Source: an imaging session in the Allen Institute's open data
# Somatostatin cells and the moving eye: two kinds of response in four visual areas

A mouse sits in front of a blank grey screen and flicks its eye sideways by a few degrees. In its primary visual cortex, the inhibitory neurons that make somatostatin barely stir. In two higher visual areas, most cells of the same class burst, about as strongly as they do when a photograph appears.

Put photographs on the screen and the primary cortex cells become sensitive to the eye too, though what matters to them is where it comes to rest. A shift of about six degrees usually changes which photograph such a cell likes best.

This account follows 63 somatostatin (Sst) cells through 75 minutes in one mouse. The experiment was designed around changing and missing images, and those events had modest effects. Eye movements, running and a short film revealed much more. The eye movements and the film each drew a line between primary cortex and the areas beyond it.

## The cells and the experiment

From other work, Sst cells are known to inhibit the dendrites of excitatory pyramidal neurons. They collect excitation from many pyramidal cells, through synapses that strengthen during repeated firing. Because these inputs come from far across the visual map, Sst cells can sum activity over space and damp responses to large stimuli (Adesnik and colleagues, 2012). They are themselves inhibited by VIP cells, another class of interneuron, which respond to running and to novel images.

Here the Sst cells carried the calcium indicator GCaMP6f and were imaged about 11 times a second, in four areas at once. Twenty-five lay in primary visual cortex (V1), at depths of 181 and 283 µm. Eleven lay in the lateromedial area (LM) at 275 µm, 22 in the anterolateral area (AL) at 175 and 271 µm, and five in the anteromedial area (AM) at 275 µm. Activity is given as a percentage of a cell's resting brightness, on a scale where a quiet cell averages 3 to 4%. Eye angles are estimates from video.

The mouse, a five-month-old male, had been trained to report image changes. On this day it only watched, head fixed on a wheel, with no rewards. It had met this set of eight photographs in just one earlier session. After five minutes of grey came an hour of quarter-second flashes, one every 0.75 seconds. The image changed 352 times, and 192 flashes were left out. Five more minutes of grey and ten showings of a 30-second film ended the session.

The basic response was conventional. Flashes excited 59 of the 63 cells. Fluorescence began to rise about 70 milliseconds after the image appeared and peaked near 0.3 seconds. A typical cell answered six of the eight images, and its second-best image drew about 70% of its best response. With the mouse still and its gaze central, responses waned over the hour by about 40 to 50% in every area, perhaps through habituation, while resting brightness held steady.

## Saccades recruit Sst cells in AL and AM, even on a blank screen

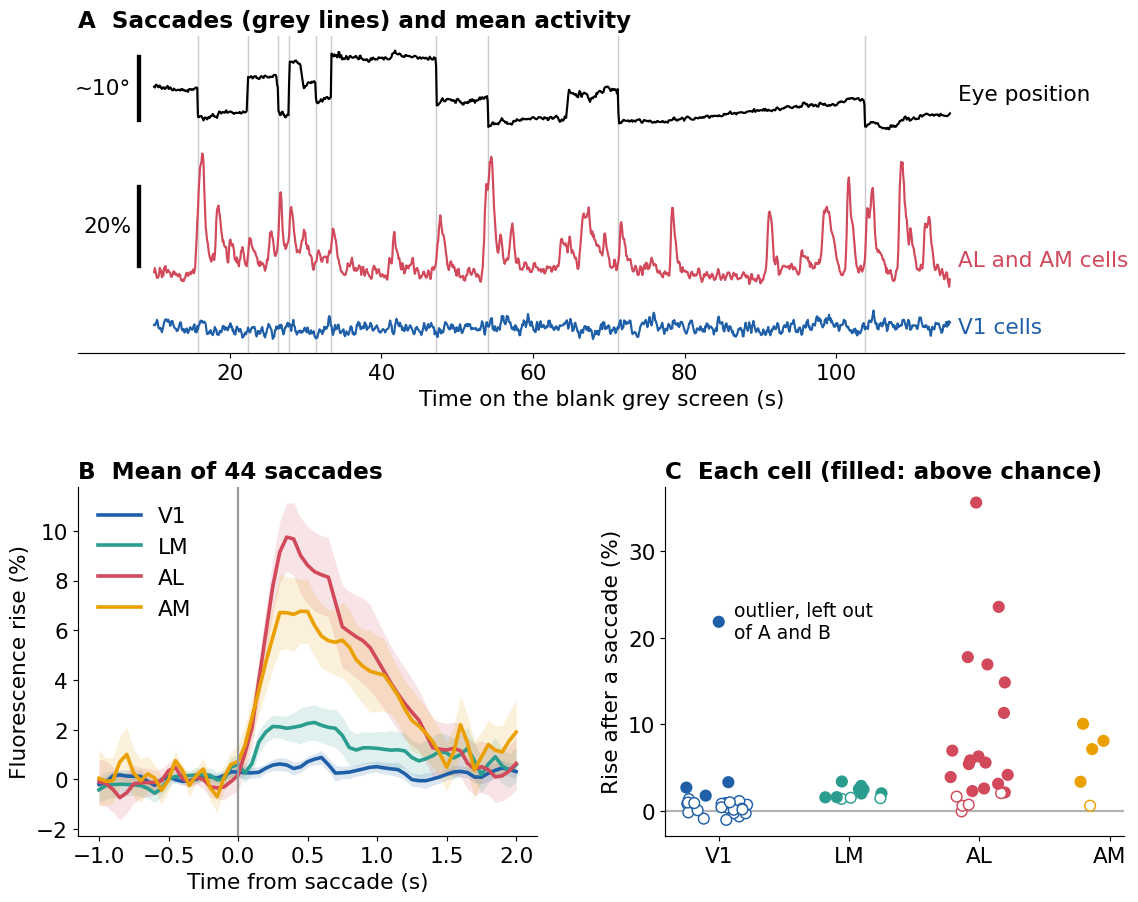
During the two grey periods the mouse made 44 cleanly tracked saccades, rapid eye movements with a median size of about 6°. They excited 17 of 22 cells in AL, four of five in AM and eight of 11 in LM, but only four of 25 in V1. No cell was reliably suppressed.

The areas differed most in the size of the response. The mean rise was 7.9% in AL, 5.8% in AM and about 2% in LM. In V1 it was 0.6%, leaving aside one exceptional cell described at the end. The V1 cells were perfectly capable of responding: an average flash raised them by 8.8%, against 5.6% in AL. The strongest AL cell rose by 36% after a saccade.

The burst began within about a tenth of a second of the movement, peaked at 0.35 seconds and was gone by about 1.5 seconds. In AL it occurred at both depths and for both directions of movement, and it did not grow with the size of the saccade. More than a hundred further saccades, made in the grey gaps between flashes, gave the same split: about 8% in AL and 5% in AM, against 1 to 2.5% in LM and V1.

Saccades often come with running, pupil dilation and small shifts of the brain, but these did not reproduce the burst. AL and AM cells together rose by 7.5% after saccades, and by 10.9% after the 11 saccades made with the wheel at rest. Without a saccade, they rose by only about 2% or less after a pupil dilation or a brain shift, and fell slightly at the start of a wheel movement. Face and whisker movements were not measured. The glow of surrounding fibres was too weak to account for the response in AL and AM, though it may contribute in LM.

Saccades were not the only trigger. Of 64 joint bursts in AL and AM on the grey screen, 25 came in the second after a saccade. That is far above the 7% expected by chance, but it leaves most bursts unexplained.

One possible source is the pulvinar, a thalamic nucleus known to send V1 a non-visual signal during saccades (Miura and Scanziani, 2022). The pulvinar also supplies AL (Blot and colleagues, 2021). In the first of those studies, saccades on a grey screen affected 66% of recorded V1 neurons. That makes the near silence of the V1 Sst cells here notable, although electrodes detect weaker responses than calcium imaging does. A guess is that AL and AM turn a movement signal into a pulse of dendritic inhibition, just as the retinal image jumps.

There is a plainer possibility. A grey screen still has edges, and cells with large receptive fields may see an edge move. The response followed the saccade and did not anticipate it, so this session cannot separate the two explanations. Saccades in darkness would.

## A few degrees of gaze reorder image preferences in V1

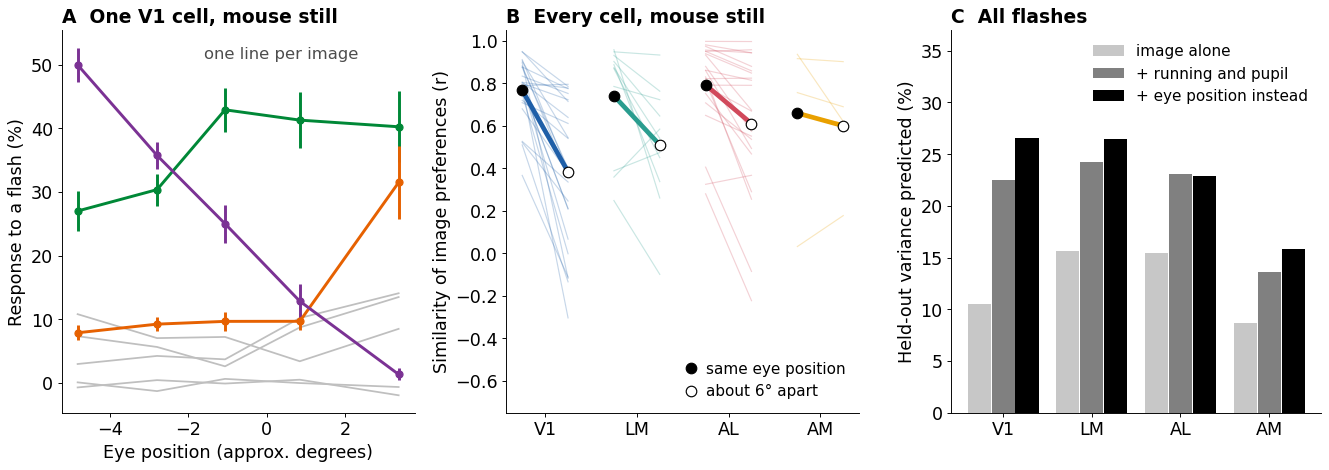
Even when the mouse sat still, its eye wandered over about 8°, drifting slowly one way and snapping back. The same photograph therefore fell on different parts of the retina. For the V1 cell in panel A, this was enough to shrink the response to one image from 50% to almost nothing, while the response to another grew fourfold.

Such reordering was the rule. With the eye in the same place, a V1 cell's responses to the eight images correlated at 0.77 between separate sets of trials. With the eye about 6° away, the correlation fell to 0.38, and it fell in 24 of the 25 cells. A V1 cell kept its favourite image about six times in ten at the same eye position, but only one time in four across the shift. In the still mouse, higher areas were more tolerant. The correlation went from 0.74 to 0.51 in LM, from 0.79 to 0.61 in AL, and from 0.66 to 0.60 in the few AM cells.

The two eye positions tended to occur at different times and pupil sizes, but neither explains the result. With gaze held constant, V1 preferences were nearly unchanged between early and late trials (0.75 within a period, 0.71 across) and between small and large pupils (0.75 and 0.72). The gaze effect also reappeared during running, when the pupil stayed wide and the eye lay further to one side. There, however, AL cells were about as sensitive (0.72 falling to 0.47) as V1 cells (0.71 to 0.44).

Single saccades make the same point. On 108 occasions the eye jumped while one image kept repeating. Which V1 cells then went up and which went down could be predicted from how they responded to that image and gaze at other times (correlation 0.51). Predictions based on the wrong image reached only 0.10.

Across all flashes, image identity alone predicted about 10% of the flash-to-flash variance in a V1 cell. Adding eye position raised this to 27%, more than running and pupil size together achieved (about 22%). In AL the two accounts tied, at 23%. The accounts overlap, because the eye moved when the mouse ran. Even so, in 54 of the 63 cells gaze added something that running, pupil, brain motion and elapsed time could not: about 6% of the variance in V1 and 1.5% in AL.

The likely mechanism is ordinary retinotopy. Moving the eye puts a different patch of the photograph in front of the pyramidal cells that feed each Sst cell, and the larger receptive fields of higher areas may soften the change. What is surprising is how little movement it takes in a cell class known for summing over space. A guess is that these cells keep much of the spatial detail of their inputs. Either way, some of their apparent unreliability is a faithful report of a moving eye.

## Running doubles V1 responses, but needs something to amplify

The mouse was moving on the wheel during 9% of flashes in the first 48 minutes of images, and during 78% in the last 12. Running multiplied flash responses by 2.4 in V1, by 1.5 in LM and AL, and by 1.7 in AM. The scattered early bouts boosted V1 at least as much as the long late run, so this was not slow drift.

However, the running mouse also held its eye about 8° to one side, and most running came late, when responses had waned. For the same image, at the same eye position and within ten minutes, running still multiplied V1 responses by 2.1 (95% interval 1.7 to 2.7). The boost also survived in AL (1.6) and LM (1.4), while the five AM cells gave no clear answer (0.7, interval 0.3 to 1.4). This comparison rests on only 170 running flashes, but it suggests that running amplifies Sst responses in LM and AL as well as in V1.

The end of the flashes provided a natural test, because the mouse kept running at about 20 cm/s for nearly 20 seconds after the screen went grey. V1 Sst activity collapsed from 20% to about 1% within roughly two seconds. In this one fast bout, and in a few slow ones on the opening grey screen, running did not raise these cells without a picture to respond to.

Earlier studies also found that running raises Sst activity during visual stimulation but has little or the opposite effect in darkness (Pakan and colleagues, 2016; Dipoppa and colleagues, 2018). In the second study, though, a plain grey screen was enough for running to excite most Sst cells, which was not so in V1 here. When a picture is present, the extra excitation from active pyramidal cells probably outweighs any extra inhibition from VIP cells.

## The film drives the cells far harder, and divides the areas again

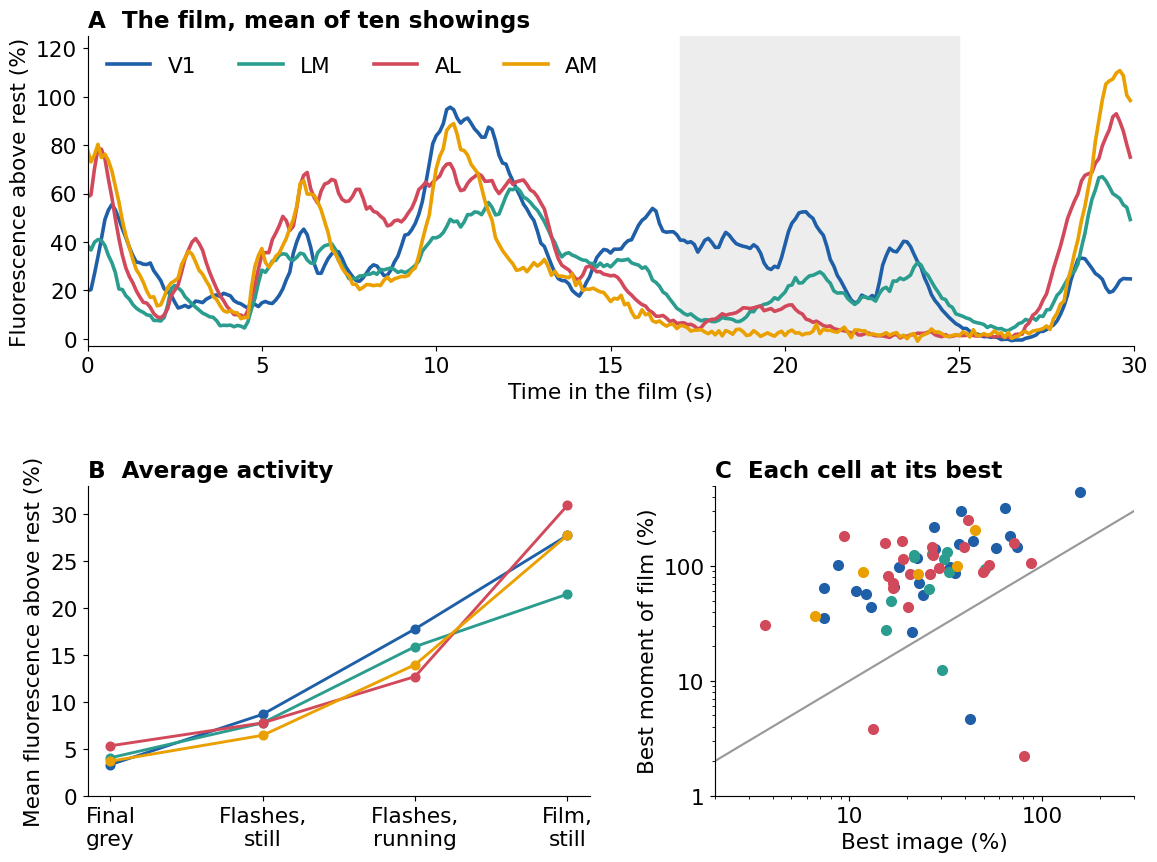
An hour of flashed photographs used only a small part of these cells' range. Mean activity was 4% on the final grey screen, 10% during the flashes and about 30% during the film. The film beat the flashes in 57 of 63 cells. It did not need running to do so: in the last two showings the mouse stood still, and activity averaged 28%, against 15% for flashes seen while running.

Nor was it only that the film has no gaps. For the median cell, the best moment of the film gave 3.8 times the average signal of the best photograph, and about twice that of a photograph seen at the most favourable gaze and running state. The responses were tied to the film's content, with a median correlation of 0.64 between single showings.

Different passages recruited different areas. Between 17 and 25 seconds, shaded in panel A, V1 cells averaged 33% while AL and AM cells were almost silent, at 6% and 3%. In the last second and a half, AL and AM reached 79% and 90%, and V1 only 26%. LM lay between the two in both passages.

AL and AM cells behaved almost as one population. The film responses of an AL cell and an AM cell typically correlated at about 0.60, as closely as those of two AL cells (0.61). Two V1 cells, though near neighbours, correlated at only 0.35, and a V1 cell and an AL cell at about 0.24.

Continuous input should suit synapses that strengthen with use, which may explain the film's power, though it also came as a change after an hour of the same eight pictures. The indicator exaggerates sustained firing, so these ratios are not ratios of spikes. AL is known to favour coarse, fast-moving patterns, and a reasonable guess is that AL and AM Sst cells share a drive from large-scale motion. That could also explain their response to saccades. The film's frames were not available to check this, and the imaged patches may have faced different parts of the screen.

## A new image peaks on its second flash, and a missing one goes unanswered

The Sst population was a weak change detector. Allowing for calcium left from the previous flash, the first flash of a new image drew a response only 10% larger than late repeats did. The second flash drew one 26% larger, and it exceeded the first in 47 of the 59 excited cells. The calcium signal thus peaked about a second after the change, and the third and fourth flashes were only slightly weaker. Strengthening synapses could cause this delay, as could a brief VIP response to the new image, or the indicator's greater sensitivity when calcium is already raised.

The average hides stable differences between cells. First-flash responses mostly ranged from 0.7 to 1.7 times the late response, and cells kept their rank across separate halves of the trials (correlation 0.85). Some fade with repetition and others build up. Sst cells in V1 are known to divide in a similar way during sustained high-contrast stimulation (Heintz and colleagues, 2022).

When a flash was omitted, 47 cells simply went on fading, and only one had risen, slightly, by the end of the gap. There was nothing like the ramp that VIP cells show when a familiar image is withheld (Garrett and colleagues, 2020). The next flash drew no rebound. Its response was somewhere between unchanged and halved, depending on how leftover calcium is counted.

## Six cells that break the pattern

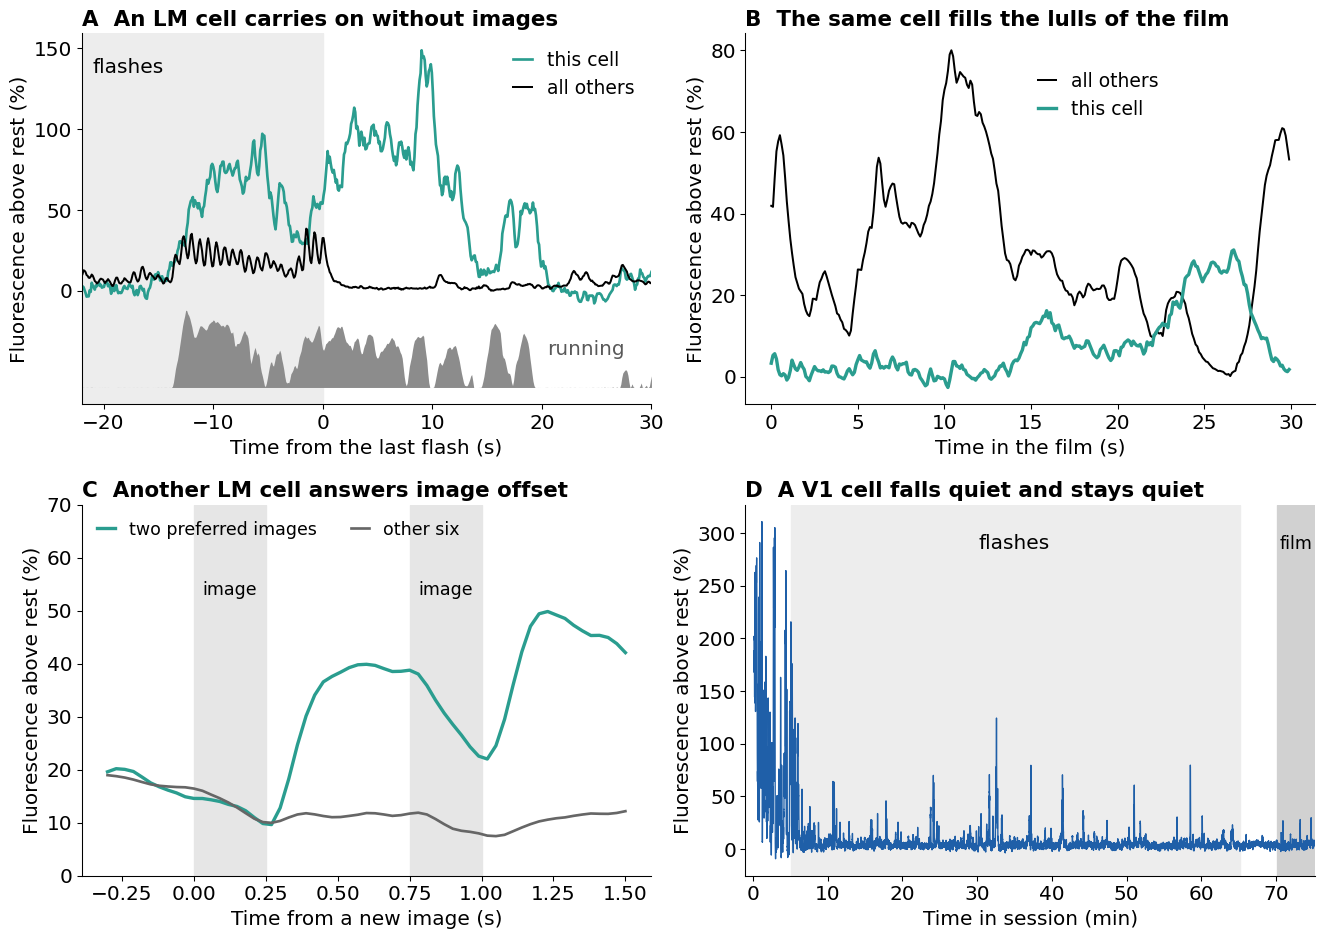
Three cells dipped during flashes, each for a different apparent reason.

One LM cell followed running (correlation 0.69) and needed no image to do so. When the flashes ended and the mouse ran on, it averaged 70% while the median cell sat at 2% (panel A). During the film it ran opposite to the rest (correlation −0.62), peaking in the lull when nearly all the others fell silent (panel B). It did so on all ten showings. Its tiny dip to flashes may come from correcting for the glow of surrounding fibres, but the film pattern was present in its uncorrected signal. This is how a VIP cell inhibited by Sst neighbours might behave, though its identity is unknown.

A second LM cell responded as images disappeared (panel C). It stayed quiet through the flash and then rose by about 20%, starting within a tenth of a second of the offset. It did this strongly for only two of the eight images, so its response carried information about a picture that had just gone. No other cell had an offset response above about 4%. Rebound from image-specific inhibition, or input from pyramidal cells that respond to offsets, could produce it. Since all flashes were equally long, so could a much delayed response to the onset.

A deep V1 cell was by far the most active cell on the opening grey screen, averaging 87% when the next highest averaged 16%. It was also the one V1 cell with a large saccade response. About a minute into the flashes it fell quiet, and it stayed near 4% when the grey screen returned an hour later (panel D). It remained visible and still fired occasionally, so it had not simply drifted out of view. The stimulus alone cannot explain this. A lasting change in the animal's state, or in the cell itself, is more likely.

Three further cells, one each in the deeper V1, LM and AL populations, responded to essentially one photograph. Their second-best image drew less than a tenth of the best response. Two of them also ignored the film that excited nearly everything else. The one in AL reached 81% for its photograph and stayed at rest throughout the film. Such cells might be fed by a small, like-minded group of pyramidal neurons. They might also not be Sst cells, since this mouse line is known to label a few percent of other interneurons (Hu and colleagues, 2013).

## What this session suggests

In this mouse, Sst cells in V1 were closely tied to the picture. Nearly all were quiet without one and sensitive to its exact place on the retina. Sst cells in AL and AM were more tolerant of eye position while the mouse sat still, rose and fell together during the film, and burst after saccades on an empty screen. LM was mostly intermediate. Running amplified responses in V1, LM and AL alike.

If this holds in other animals, dendritic inhibition in V1 tracks the detail of the current view, while in AL and AM it also marks the moments when the view moves. That remains a hypothesis. Each area was sampled at a single site facing an unknown part of the screen, AM by only five cells, and the pyramidal neurons receiving the inhibition were not recorded.

